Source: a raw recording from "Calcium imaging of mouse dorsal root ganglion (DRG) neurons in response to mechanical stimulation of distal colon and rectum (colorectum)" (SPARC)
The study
The authors keep mouse colorectum, spinal nerves and T12 to S1 DRGs connected ex vivo in warm Krebs solution (32–34°C), stimulate the colorectum mechanically and then chemically, and record sensory neuron responses to learn which afferents are chemosensitive and where they lie.

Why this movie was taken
It is one of many recordings made to survey responses ganglion by ganglion; it was not chosen for what it shows. It films a whole L6 DRG of a female mouse (25.1 weeks, saline group). VGLUT2 sensory neurons express GCaMP6f (brighter when calcium rises); only a small share of them serve the colon. The stimulus, read from the file name, is probably graded distension (steps from 15 to 60 mmHg); onset times are not recorded. Top: widefield fluorescence, reduced in size. Bottom: same field, aligned, rise over baseline relative to surroundings (black none, white 4%), lightly smoothed; it hides field-wide changes, and focus shifts, movement or debris can light it up. Rings or crescents during shifts are probably dust on the optics. 175 frames, one in 12 of 2100, so brief events can be missed; no time stamps or scale.

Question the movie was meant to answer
Do any neurons in this ganglion change their calcium signal during colorectal stimulation, and if so, which and when?

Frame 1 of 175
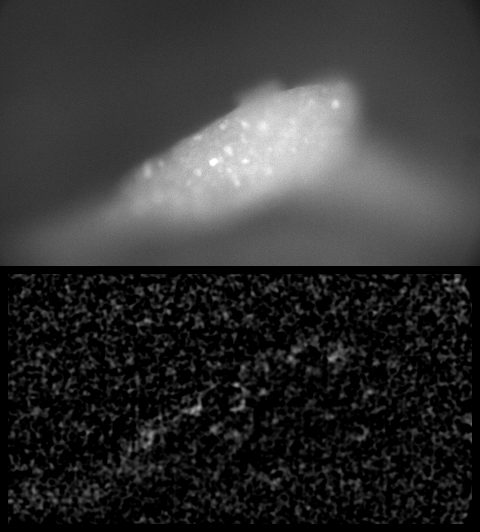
The L6 dorsal root ganglion houses the cell bodies of sensory neurons, each with one axon that splits into a branch to the periphery and a branch to the spinal cord. In mice, L6 afferents reach the colorectum mainly through the pelvic nerve. Stretch of the gut wall opens mechanically gated channels in their endings, and the resulting spikes travel toward the cord and can invade the soma, where voltage-gated channels admit calcium. GCaMP6f in the VGLUT2 neurons then brightens. Distension should therefore pick out the few somata that serve the colon, with low-threshold afferents joining at mild pressure and others only at higher steps.

For now the ganglion appears to be at rest. A couple of dozen somata stand out from the hazy glow of deeper and out-of-focus cells and fibres, the brightest near the middle and another isolated near the blunt end, while dimmer nerve or root tissue extends from both ends. Their standing brightness probably reflects indicator level, depth or resting calcium, so it does not show that they are firing. The rise map has no clear soma-sized response, only faint patches and crescents along the ganglion's margin and around bright cells, more consistent with slight tissue movement than with calcium entry.

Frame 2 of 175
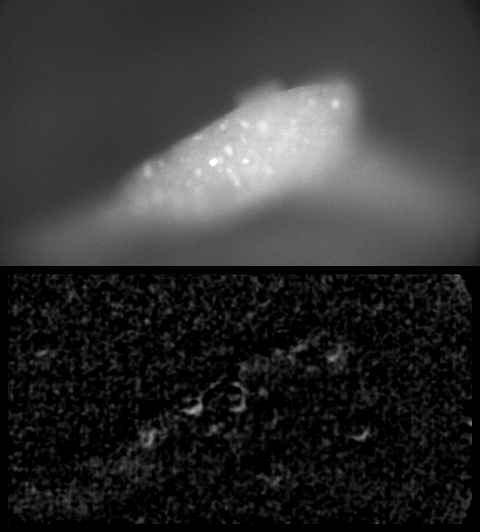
The ganglion's sensory neurons still give no convincing calcium response. The same somata stand out at much the same brightness, and none has newly lit up. Crescents and thin arcs along the ganglion's margin and beside bright cells look clearer in the rise map, but mainly because its grain is lower; the ganglion itself has neither moved nor changed focus measurably since the first frame. Similar marks appear in the empty bath and over the tissue beyond the blunt end, where there are no resolvable somata to respond. Spike-driven calcium entry should raise GCaMP6f across a whole cell body, not along one edge, so these marks fit fixed dust and tissue edges rather than firing.

Either the colorectum has not yet been distended, or any colonic afferents here are not firing enough to load their somata with visible calcium. A brief transient between the sampled frames could also have been missed.

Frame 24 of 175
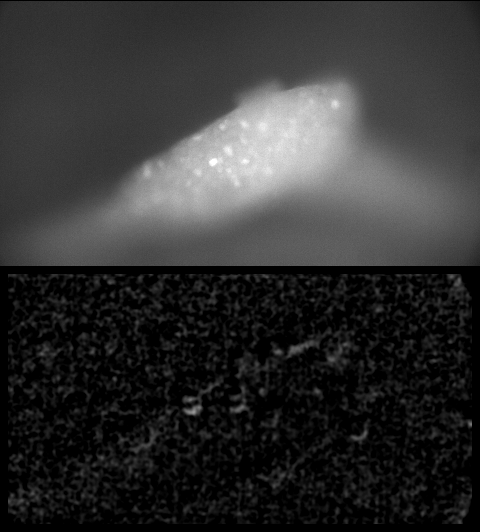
The ganglion's sensory neurons stay quiet across this interval. The same somata hold nearly the same brightness, including the brightest one near the middle and the isolated one near the blunt end, and none shows a lasting whole-cell rise in GCaMP6f.

The signals in the rise map also behave unlike firing neurons. The small rings and crescents in mid-ganglion persist with little change, as does the crescent beyond the blunt end where no somata can be resolved. A spike burst should instead fill a soma quickly and then fade as pumps and exchangers clear the calcium. The diffuse band along the margin toward the tapered end weakens by the end without resolving into cells. The ganglion stays in place through frame 23, so slow focus drift or bleaching explains that fading better than tissue movement or firing.

Only in the current frame does the whole ganglion begin to shift. Until then this is probably baseline before distension, because a filling gut should tug on the nerve that ties it to the ganglion. Brief responses or cells below the focal plane could still be missed.

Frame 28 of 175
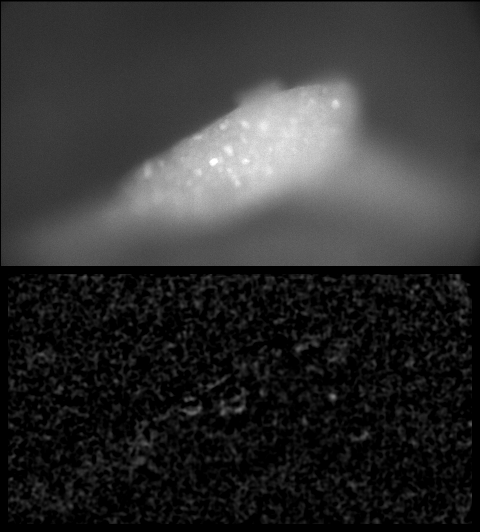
One sensory neuron toward the blunt end of the ganglion is probably loading calcium. Its GCaMP6f shows no rise at 25, then a compact, filled spot about the size of a soma appears at 26 and climbs through 28. It lies inside the ganglion, on the interior side of the isolated bright neuron, where the raw fluorescence shows no distinct cell. That would fit a dim or deeper soma with low resting calcium. The rise is only about 3% in the raw fluorescence, which one or a few spikes could give: in a similar preparation single spikes usually raised somatic GCaMP6f by more than 3% (PMC6513768).

The whole ganglion is displaced at 24 to 25, one or two frames earlier. Recordings of the same ganglion at other focal planes show a displacement with almost the same timing, so the gut is probably being distended and pulling on its nerve. The spot then strengthens while the marginal band and the crescent beyond the blunt end fade, so movement alone explains it poorly. A neuron starting this soon after the pull would fit a stretch-sensitive afferent with a low threshold, but colonic identity is unproven. A smooth decay would support firing; the other somata remain quiet.

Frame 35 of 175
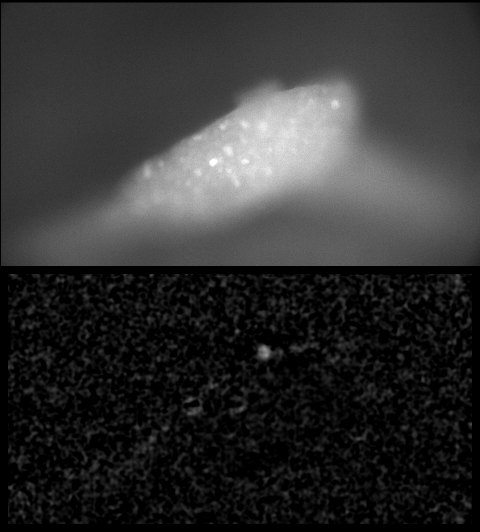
One cell on the ganglion's long margin is probably taking up calcium. A filled GCaMP6f rise, broader than a sharp soma, appears at the small hazy bulge there, strengthens over several sampled frames to a peak near 33, then weakens slightly. It stays in place while the mid-ganglion rings shrink and the band toward the tapered end first strengthens, then fades. The ganglion meanwhile stays displaced and even creeps further, so movement does not easily explain a signal that peaks and eases. Another recording of this ganglion, focused closer to the bulge, shows a sharp soma lighting up at the matching place, so this is probably a real neuron blurred by depth.

A sustained rise would fit repeated spikes admitting calcium faster than pumps and exchangers remove it, as in an afferent firing during held distension, though colonic identity is unproven.

The neuron near the blunt end peaks at 28 and fades smoothly to background by 33. A fast rise and a decay over about a second are what a short burst of spikes should leave, so that candidate is strengthened. Other somata remain quiet.

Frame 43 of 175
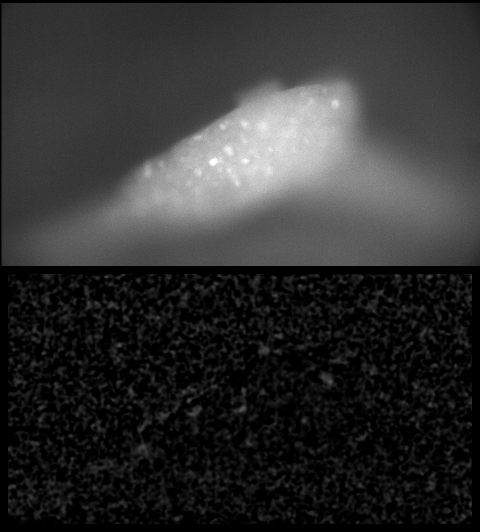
The probable marginal cell is now clearing its calcium. Its GCaMP6f rise holds to about 39, then declines to a faint remnant in the same place. The ganglion stays displaced and the mid-ganglion rings persist through the decline, so the decay is not tissue shift reversing. If the gut is still distended, firing that adapts, with pumps and exchangers then outpacing entry, would fit better than pressure release.

As it fades, a broad, uneven rise appears from 36 close to the isolated bright neuron. It is a new site, roughly two soma widths nearer that bright neuron than the blunt-end spot that rose at 26 to 30. In another recording of this ganglion, at another focal plane, a sharp soma at the matching place responds strongly, so this is probably a neuron out of focus here. The original blunt-end neuron also flickers again, weakly and briefly, at 37 to 39, as a second small spike burst would. Two neighbouring cells therefore replace what could look like one cell returning. Different thresholds or adaptation could stagger these afferents, but so could unrelated activity, and the bright somata remain quiet.

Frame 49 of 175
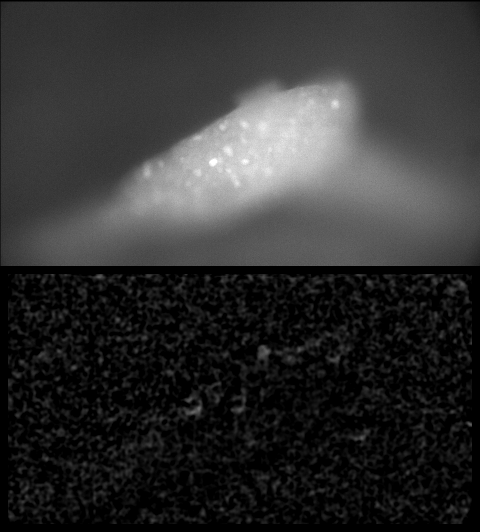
The probable cell at the marginal bulge loads calcium a second time. Its GCaMP6f remnant reaches a minimum at 45, then a filled spot returns in the same place, strengthens over about three sampled frames to a peak at 48 and is still present now. Recurrence at a fixed spot fits a neuron that fired, cleared its calcium and was driven again. The ganglion was still displaced when this began, so a fresh pressure step is not needed; renewed firing during one held stretch would do.

In the current frame the whole ganglion springs partly back, about 25 sampled frames after it was first displaced, and the crescents and faint marginal patches strengthen with it. The bulge rise came about three frames earlier, so this shift did not create it. If the displacement reflects gut stretch, pressure has probably just been released.

The rise beside the isolated bright neuron does the opposite, holding briefly before fading while the ganglion is still in place. Afferents with different adaptation could alternate like this. The first blunt-end neuron and the bright, in-focus somata show no response, and colonic identity remains unproven.

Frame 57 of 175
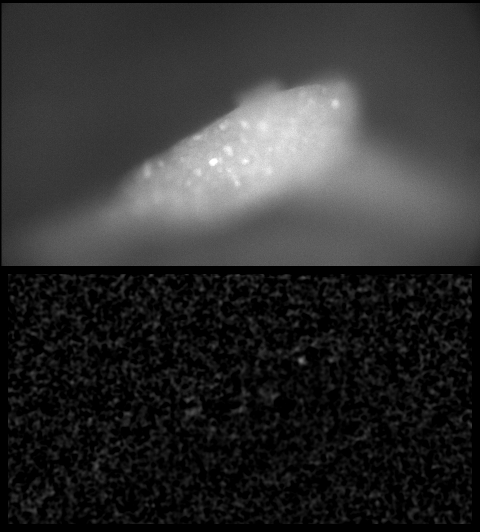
A sensory neuron between the marginal bulge and the isolated bright neuron has probably begun to load calcium. A weak GCaMP6f rise is present just inside the ganglion's margin at about 50; it becomes a compact, filled spot by 54 to 55 and lasts to the current frame. The ganglion holds its partly returned position from 49 to 56 and is displaced again only at 57, so the spot grew while the tissue was still. When that new displacement fades the mid-ganglion crescents and marginal band, the spot remains. Spikes driving calcium entry fit well, and another recording of this ganglion shows a sharp, active soma at the matching place. It began while the gut was probably relaxed, however, so held distension does not explain it; after-discharge or spontaneous firing could.

The bulge cell clears over the same frames, falling smoothly to a low remnant at 56 while the marginal marks stay strong. That mismatch argues for calcium removal after a brief burst rather than movement.

The second displacement would fit another distension step. A faint, broad patch in mid-ganglion is too weak and too close to a dark patch to call. The bright somata remain quiet.

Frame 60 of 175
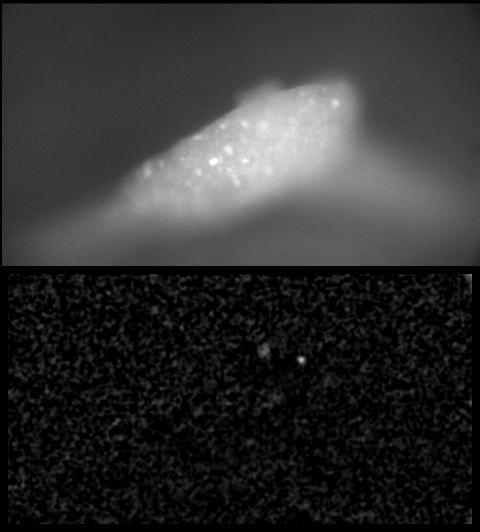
The probable sensory neuron just inside the ganglion's margin, between the bulge and the isolated bright neuron, still has raised calcium and is gaining more. Its GCaMP6f signal dips at 58, then becomes clearly stronger by the current frame, compact and fixed in place. This second, faster climb follows the new displacement of the ganglion at 57 by one or two sampled frames, as added stretch-driven firing would. The near-absence of mid-ganglion crescents reflects the displaced position rather than a still tissue, so on its own it does not exclude movement; the spot's compact shape and its earlier start in still tissue are the better evidence.

The bulge cell rises for the third time, starting one frame after the displacement. Its patch is uneven and briefly ring-like; GCaMP excluded from a nucleus could do that, but so could blur of an out-of-focus soma.

Two cells strengthening just after the ganglion is pulled fit a shared drive, probably the next distension step. The pull itself remains a rival for the blurred bulge signal. The bright somata remain quiet.

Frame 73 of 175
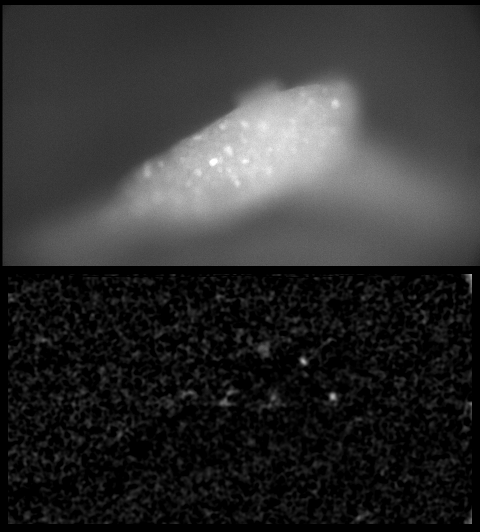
The sensory neuron just inside the long margin, between the bulge and the isolated bright neuron, has probably held raised calcium throughout this interval. Its GCaMP6f signal peaks at 61 to 62, a raw rise of nearly 5%, dips near 67, partly recovers, then stays weaker but compact. A dim soma seems to lie at that spot in the raw fluorescence, which strengthens the case for a real cell. Continued firing with some adaptation would balance entry against clearance in this way, while a single burst should decay more smoothly.

Toward the blunt end, the blurred site beside the isolated bright neuron rises again, peaks at 64 and fades by about 69. The first blunt-end neuron, deeper in the ganglion, then responds more strongly than before: after a faint flicker near 62, it climbs from 70 to a compact, filled peak by 73 at exactly the place that lit up at 28. It is therefore a returning neuron rather than a newly recruited one, and debris is less likely.

The bulge signal weakens and returns but stays diffuse. The ganglion remains displaced and creeps a little further, which explains the returning mid-ganglion crescents. Several dim cells active during this probable second distension step fit a shared stretch drive, although their different timings argue against a single simple trigger; the bright somata remain quiet.

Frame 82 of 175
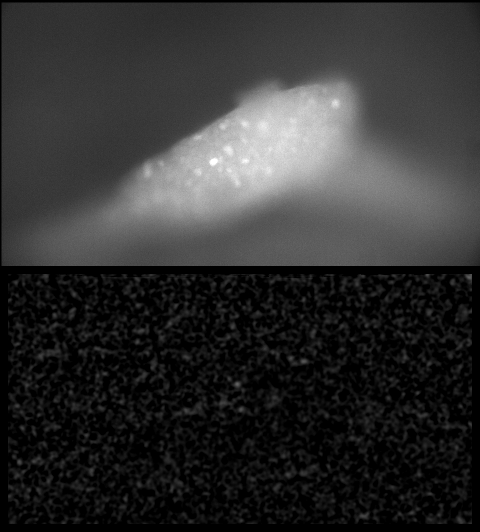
The active sensory neurons are probably clearing their calcium, leaving the ganglion close to its baseline. The neuron deeper inside the blunt end peaks at 73 to 74 and loses almost all its GCaMP6f rise by 79. It stays compact and in place as it fades, and the ganglion does not spring back until 82, so neither the tissue shift nor, probably, pressure release explains the decay. A burst that ended, or firing that adapted, during the hold fits better, with pumps and exchangers then removing the calcium. At about a fifth of a second per sampled frame, the fall takes about a second, like the one- to two-second recovery reported for GCaMP6f in DRG somata (PMC6513768).

The neuron just inside the long margin declines more slowly, persisting as a weak spot until only a faint remnant is left. Longer residual firing or slower clearance could explain the difference. The bulge signal falls to background by 79 as well, while the ganglion is still displaced, so its fading also looks like falling calcium rather than movement.

The return of the ganglion in the current frame, again about 25 frames after the pull began, probably marks the end of the second distension step. It collapses the crescents. A tiny new mid-ganglion spot is too faint to call, and the bright somata remain quiet.

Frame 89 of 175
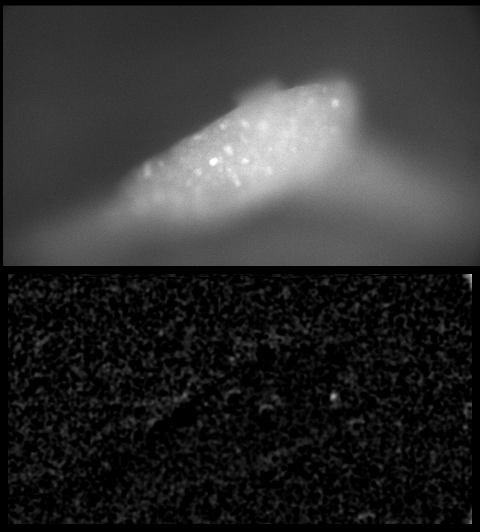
The sensory neuron inside the blunt end, on the interior side of the isolated bright neuron, has probably fired another burst and is starting to clear its calcium. Its GCaMP6f signal rises from 83, climbs quickly to a compact, soma-sized peak at 86 to 87, then weakens. The spot lies exactly where the deeper neuron fired earlier, so this is very likely the same cell driven again, now more strongly. Rapid calcium entry followed by slower removal fits.

The timing is informative. The ganglion had sprung back at 82 and stays there until it is displaced again in the current frame, so the whole rise and the first part of the fall happen in still tissue. Movement therefore explains it poorly. If the returned position means the gut is partly relaxed, this burst came between distension steps: after-discharge, incomplete emptying of the gut, a response to release or spontaneous firing could drive it, but not simply a held step.

The remnant just inside the long margin brightens slightly at 83 to 84, then fades out as this cell rises, so the two are not simply co-active. The bright somata stay quiet.

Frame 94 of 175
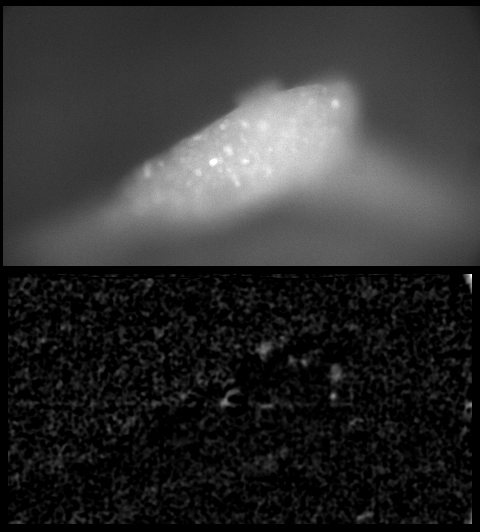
Several sensory neurons toward the blunt end may be loading calcium together, but the tissue is shifting too. The neuron deeper inside this end has cleared part of its calcium, weakening early and then holding as a compact spot, as if some firing continues. A broader rise then builds over about three sampled frames at or beside the isolated bright neuron, the first hint that this cell may not be quiet. The bulge signal returns soon after, with small weak spots just inside the long margin near the neuron that fired earlier.

A shared drive such as distension could recruit these cells almost together. However, the new rises are diffuse or uneven, and the mid-ganglion crescent sharpens as they appear, so displacement may explain some of them. Distension could also tug the attached nerves, making movement and firing coincide. The earlier blunt-end neuron remains the best candidate, because its rise came before this shift.

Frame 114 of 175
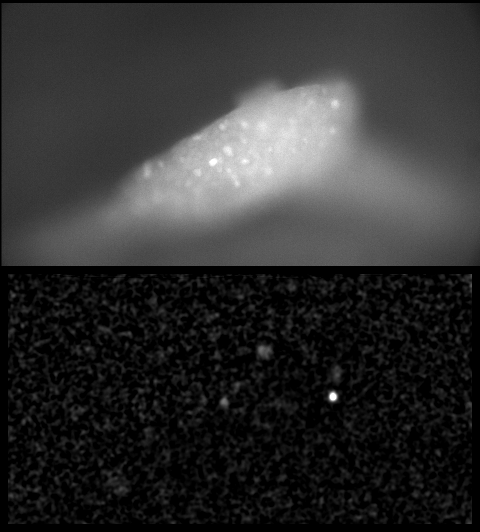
The sensory neuron deeper inside the blunt end, on the interior side of the isolated bright neuron, has very likely fired two strong bursts. Its GCaMP6f signal climbs from 98 to near the top of the scale at 100 to 103, falls to about a sixth of the scale by 108 to 109, then rises again from 110 and saturates from 112 to 114. The raw fluorescence of the cell rises about 7% in the first burst and 9% in the second. A compact soma now stands out there where the previous frame showed none clearly, so debris or a mapping artefact is very unlikely. The ganglion stays displaced without change from 90 to 113 and springs back only in the current frame while the cell stays bright, so tissue shift does not explain it.

Calcium channels probably load the soma during each spike train, and pumps and exchangers clear it between them. Both bursts begin within one continuous displacement, so two separate distension steps are an unlikely cause; grouped firing during one held stretch fits better. Gut contractions could also group the spikes, although a similar preparation bathed the gut in nifedipine, which weakens contraction (PMC6513768). Spontaneous bursting is not excluded.

The blurred signals at the isolated bright neuron and the bulge fade and weakly return, remaining less certain; a faint mid-ganglion spot sits where a crescent was.

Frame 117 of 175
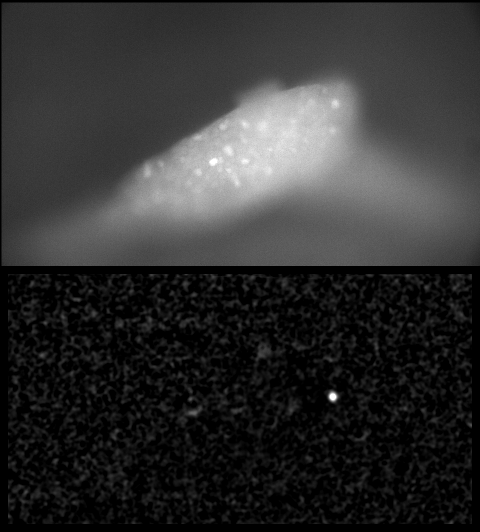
The sensory neuron deeper inside the blunt end is still holding high calcium, so its second strong response is sustained rather than a brief spike of activity. Its GCaMP6f rise stays compact and at or near the top of the scale in every sampled frame from 114 to 117. The ganglion sprang back at 114, so the probable distension step has already ended and a held stretch is not a good explanation. Firing that outlasts the step, stretch remaining in an incompletely emptied gut, or a large calcium load that clears slowly would each fit. The scale saturates, so the start of a decline could be hidden; the raw fluorescence stays close to its peak through 116.

The weaker signals behave differently. The patches at the bulge, beside the isolated bright neuron and in mid-ganglion fade over these frames while the mid-ganglion crescents return. Loss of stretch drive and the tissue's changed position came together, so neither can be singled out for these blurred sites. The blunt-end neuron's persistence through the same shift further supports a real response, though colonic identity remains unknown.

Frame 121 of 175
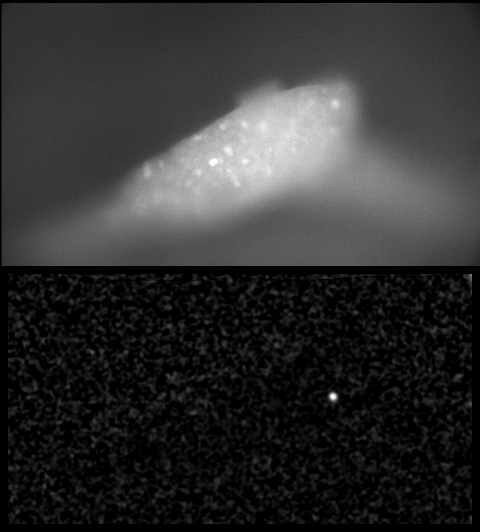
The sensory neuron deeper inside the blunt end has begun to clear calcium from its second strong response. Its GCaMP6f rise stays compact and fixed in place, but the brightest core shrinks and its soma dims in the raw fluorescence from about 118 onward. The ganglion keeps its returned position throughout this decline, so the fading does not simply follow tissue shift.

Removal by pumps, exchangers and mitochondria probably now exceeds entry, as firing slows or stops. After the intense rise at 101 the cell had fallen to about a sixth of the scale by 108, yet seven sampled frames after 114 it is still strongly raised. Continued low-rate firing or a larger calcium load could explain this longer response. The decline starts about four sampled frames, just under a second, after the ganglion sprang back at 114, so firing that slows after pressure release would fit.

The bulge patch fades into background during the same interval, as expected if its drive has also stopped, and no other soma takes over, so only this one neuron is now convincingly active.

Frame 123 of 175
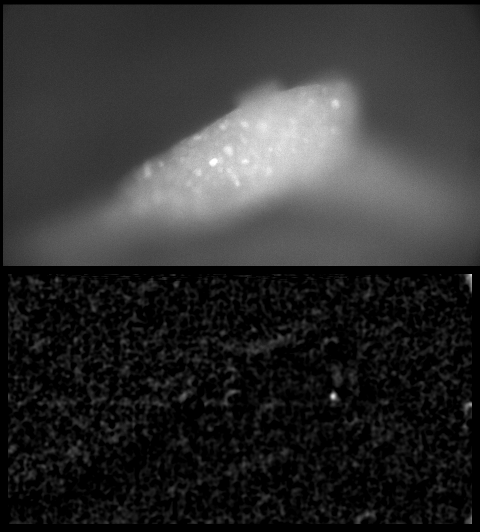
The sensory neuron deeper inside the blunt end keeps clearing calcium from its second strong response. Its GCaMP6f rise shrinks at each sampled frame to a smaller, weaker core that stays in place, and its soma is harder to pick out in the raw fluorescence. This extends a decline that began before the current shift, so removal by pumps, exchangers and mitochondria probably still outpaces entry as firing slows or stops. At almost two-thirds of the scale the cell is far from baseline, so residual firing remains possible.

The whole ganglion is displaced for the fourth time at 122. It was pulled about 33 sampled frames after each previous pull, a regularity that fits a series of imposed distension steps better than spontaneous movement. The mid-ganglion crescents, a band along the bulge's outer edge, faint patches beside the isolated bright neuron and arcs well outside the ganglion appear with it, so displacement explains them better than recruitment of new afferents. The blunt-end neuron does not brighten in the first two frames of this pull, so it is not simply driven by stretch onset here, and no other soma shows a filled rise yet.

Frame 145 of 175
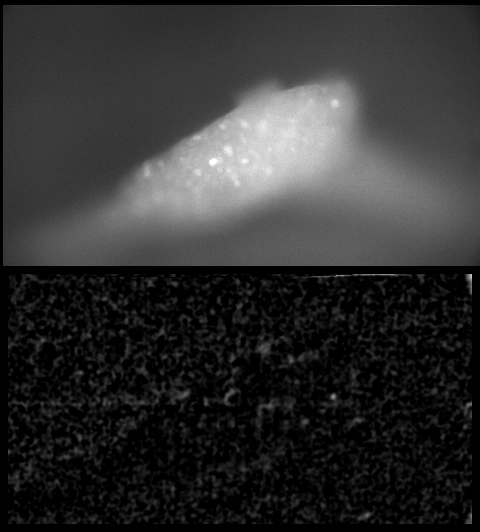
The sensory neuron deeper inside the blunt end has very likely fired another strong burst, after never fully clearing the last one. Its GCaMP6f signal sinks only to about half of the scale, with a small bump at 128 and a minimum near 131, so some firing probably continued. It then climbs from 136, nears the top of the scale at 139 to 141 and falls to about a third by 145. The ganglion stays displaced throughout and the mid-ganglion crescents persist, so tissue shift does not account for this rise and fall. The fall also begins before any return of the tissue, so a spike train ending or adapting during the hold fits better than pressure release. Grouped firing within one probable distension step would explain the pattern; spontaneous bursting remains possible.

The bulge patch fills at 124 to 125, two or three sampled frames after the ganglion was pulled, and lasts through most of the interval. The bulge cell seems to follow the pull more closely than the blunt-end neuron does, although its blur leaves movement as a rival. A small, faint spot just inside the long margin appears from 134, but it lies closer to the bulge than the neuron active earlier; that neuron's own site rises only slightly at 143 to 145. The brightest somata remain quiet.

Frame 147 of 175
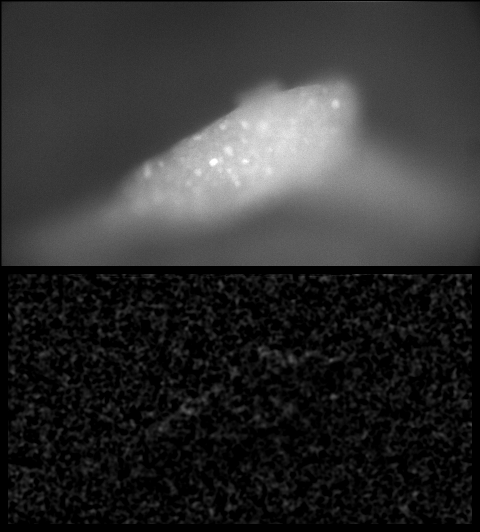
The sensory neuron deeper inside the blunt end is returning toward baseline after its latest burst. Its weak GCaMP6f spot dims in 146 and is only a faint remnant in 147. The decline was well under way by 145, before the tissue moved, so it probably reflects pumps and exchangers finishing clearance once firing had slowed or stopped.

The ganglion springs back at 147, about 25 sampled frames after its fourth displacement began, as after each earlier pull. If these pulls are distension steps, the fourth has just ended. The return explains why the mid-ganglion crescents change by 147 and probably explains the faint rise that now follows the long margin toward the tapered end, since it traces the edge rather than filling somata. The somata toward the blunt end stay about as sharp as before, so a focus change is unlikely to hide much residual calcium. The bulge patch weakens at the same time, which fits either loss of its drive or the changed position. No new afferent is convincingly recruited.

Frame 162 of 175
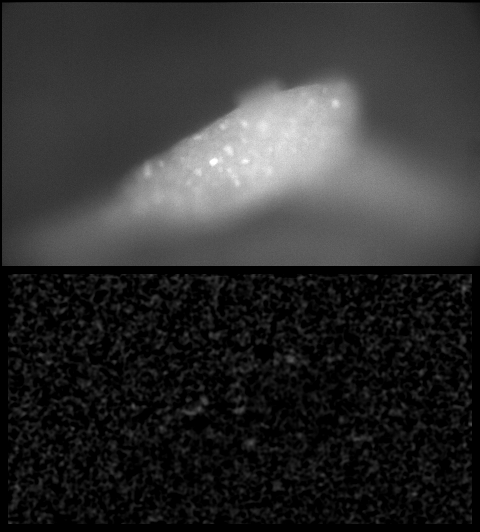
The strong blunt-end neuron settles close to baseline, then shows one small transient that peaks at 155 and is gone by about 159. It is compact, in exactly the same place, and about two-thirds as large in the raw fluorescence as the cell's first rise near 28, so one or a few late spikes are likely. The ganglion has been back in its returned position since 147, so this is not a response to a held pull. Its strong firing has stopped with the last displacement, as expected if distension supplied most of the drive.

A sensory neuron just inside the long margin, between the bulge and the tapered end, may also have fired. Its GCaMP6f rise is absent at 152, appears as a small filled spot at 154 to 155, peaks at 157, weakens by 159 and is faint by 162. The mid-ganglion crescents were already strong at 149 to 152 without this spot, so tissue shift alone explains it poorly. However, weaker flickers came and went at this site earlier, it lies beside the dust ring, and the raw fluorescence shows no distinct new soma. A dark patch also develops at the bulge as it appears, so local movement or debris remains a real alternative. At the earlier site just inside the margin beyond the bulge, faint signals remain too weak to call renewed firing.

